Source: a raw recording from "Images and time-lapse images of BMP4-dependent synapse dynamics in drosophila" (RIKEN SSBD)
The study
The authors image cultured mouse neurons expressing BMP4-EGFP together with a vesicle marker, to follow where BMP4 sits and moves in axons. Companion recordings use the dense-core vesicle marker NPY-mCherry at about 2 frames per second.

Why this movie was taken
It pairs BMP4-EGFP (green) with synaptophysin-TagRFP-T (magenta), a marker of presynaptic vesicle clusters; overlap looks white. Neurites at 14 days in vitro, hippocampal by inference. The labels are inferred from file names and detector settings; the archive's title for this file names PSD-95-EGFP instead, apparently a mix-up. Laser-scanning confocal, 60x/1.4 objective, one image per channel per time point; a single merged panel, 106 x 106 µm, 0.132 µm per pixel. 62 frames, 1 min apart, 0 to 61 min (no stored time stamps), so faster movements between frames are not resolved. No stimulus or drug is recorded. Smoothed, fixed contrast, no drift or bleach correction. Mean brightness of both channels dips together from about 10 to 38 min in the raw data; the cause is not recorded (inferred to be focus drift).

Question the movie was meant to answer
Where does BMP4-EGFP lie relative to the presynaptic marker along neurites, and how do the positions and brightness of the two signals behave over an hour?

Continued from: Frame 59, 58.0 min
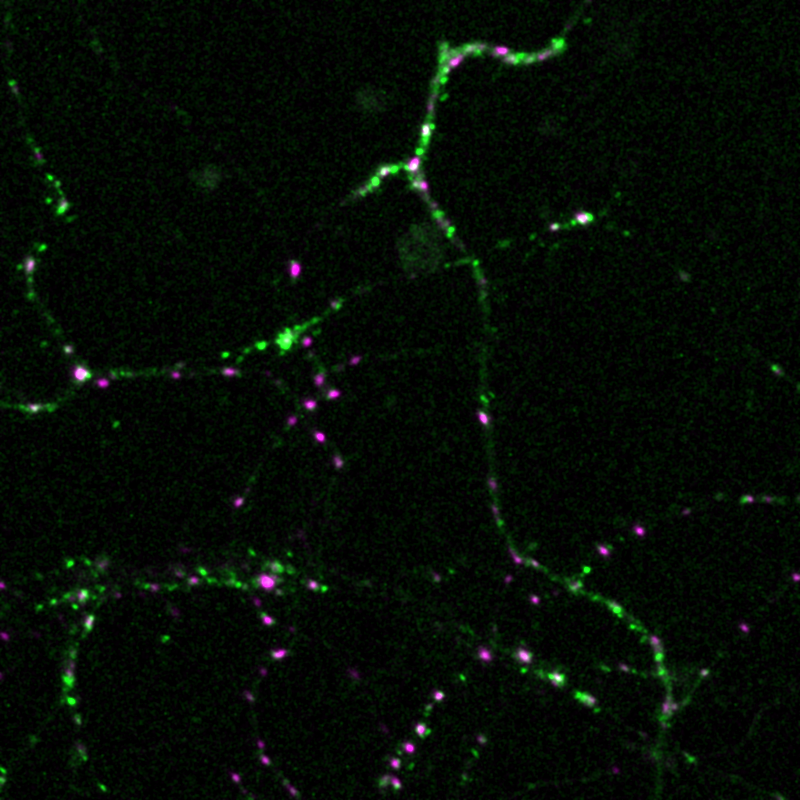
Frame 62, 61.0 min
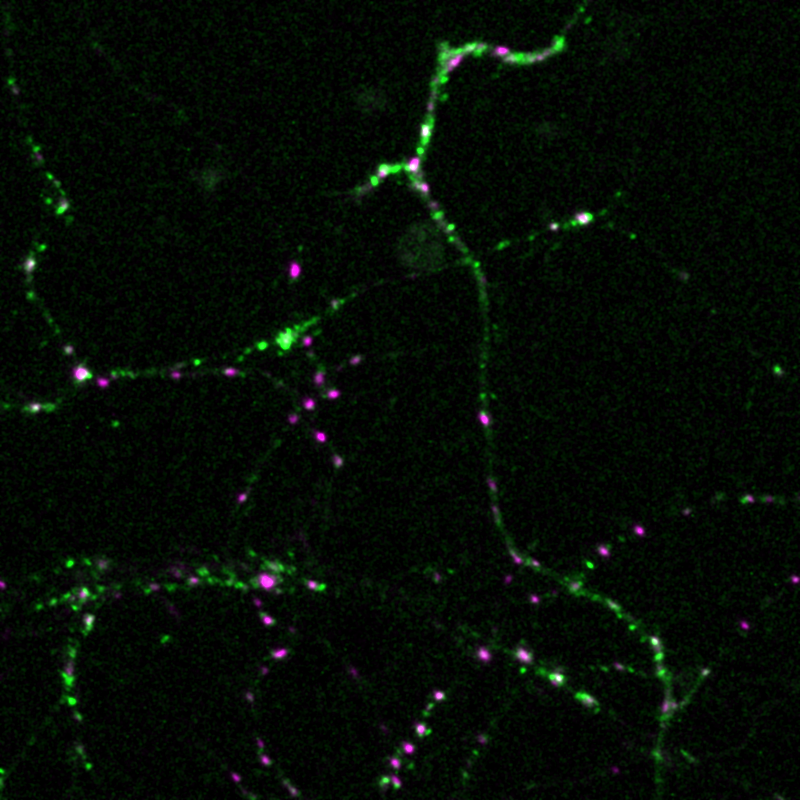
The neurons end the hour as they began: vesicle pools mostly anchored, BMP4 carriers passing between them. Just beyond the large BMP4 store, a compact BMP4 punctum moves about 4 µm further from the store between 58 and 59 min, then stays between two synaptophysin clusters through 61 min. One carrier moving and being captured outside a bouton fits best. On the long neurite, the unusually bright BMP4 spot is back near its 57-min place at 59 min and lies about 4 µm further from the offshoot by 61 min, so the carrier or group probably reversed.

At the bright bouton on the long neurite, the newly arrived BMP4 overlaps synaptophysin less by 61 min, but a compact punctum remains at the bouton's edge, so the cargo probably shifted rather than left. The carrier on the thin offshoot remains within about 1 µm.

The far-right synaptophysin pair is nearly still again, and the packet that travelled early holds its place. The cluster low on the neurite below the store backs up about 1 µm with its BMP4. The side-branch swelling gathers at 59 min, broadens by 60 min and narrows again by 61 min; a motile tip is possible after all.

Over the hour, BMP4 only partly overlaps presynaptic pools and mostly exchanges independently of them, with at least one cluster moving together with BMP4; the large store persists throughout.

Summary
These neurites keep most synaptic-vesicle pools anchored while BMP4 carriers are redistributed around them. Synaptophysin clusters, probably en passant boutons, largely hold their places for 61 min; about four in five of some 80 tracked end within 0.7 µm of where they began. A few are mobile: two join within the first minute, one packet splits off and travels until about 10 min before being captured where a smaller spot already sat, and a far-right pair moves episodically and unequally. Small BMP4 puncta come and go on a scale of minutes. One passes a synaptophysin cluster at 26–28 min, and positions at 35–37, 38–41 and 58–59 min fit transport with pauses, probably by motors on microtubules, but one-minute sampling cannot link them into certain tracks. Capture can be reversible: the outermost spot on the thin far-right neurite holds extra BMP4 from about 37 to 48 min, loses it as a punctum appears beside it, and regains it from 56 min. A large BMP4 store with little synaptophysin persists throughout. A diffuse swelling on the side branch repeatedly gathers, spreads and shifts. Dimming from about 10 to 38 min, probably focus drift, largely recovers for BMP4; synaptophysin stays somewhat dimmer, perhaps from bleaching.

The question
The movie answers partly. BMP4 lies in puncta along neurites, some on or beside presynaptic clusters and many between them; many boutons show little BMP4 (0, 32 and 61 min). Most synaptophysin positions are stable, whereas small BMP4 puncta turn over and the large store stays. BMP4 can visit a bouton for about a minute without the vesicle pool dispersing (24 and 49 min, on the long neurite), or stay at its edge (57–61 min). An edge position would suit dense-core carriers, which in other neurons lie mainly at the border of the vesicle cluster (PMC6187028). In the companion recording, BMP4 and NPY share many moving tracks, supporting that identity. Brightness is harder to read: the shared dip limits comparisons between 10 and 38 min, and fading alone cannot separate departure, secretion and focus change. Confocal overlap cannot show that both proteins share a vesicle. Unequal expression between axons could explain BMP4-poor boutons, and the labels themselves are inferred.

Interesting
1. A synaptophysin cluster splits, and its moving part is still near its new site at 61 min (compare 0, 14 and 61 min). This could be a vesicle packet feeding a small existing release site. The separation is clear; synaptic function is unknown. Imaging with bassoon, a postsynaptic marker and a vesicle-recycling reporter would test it.

2. A BMP4-poor cluster low on the neurite below the store gains BMP4 at 31–33 min, then starts to move back and forth by 1–2 µm with it until 61 min. The two cargoes may form one mobile packet, or a stretch of process may slide. The gain and the shared movement are clear; that one caused the other is a guess. Faster two-colour imaging with a membrane marker would help.

3. The large BMP4 store persists beside synaptophysin-rich beads. It might be a reservoir that captures and releases carriers, or stalled or degradative cargo. Persistence is certain, exchange is not. Local photobleaching or photoconversion, with NPY and lysosome markers, would distinguish these.

4. The side-branch swelling, with mixed BMP4 and synaptophysin signal at 14 min, cycles over minutes and sometimes leaves puncta behind. It could be a motile axonal tip or loosely held membrane cargo. I am confident that its shape changes, but not of the cause. Faster z-stacks with a membrane marker and an actin probe, then actin or microtubule inhibitors, would help.

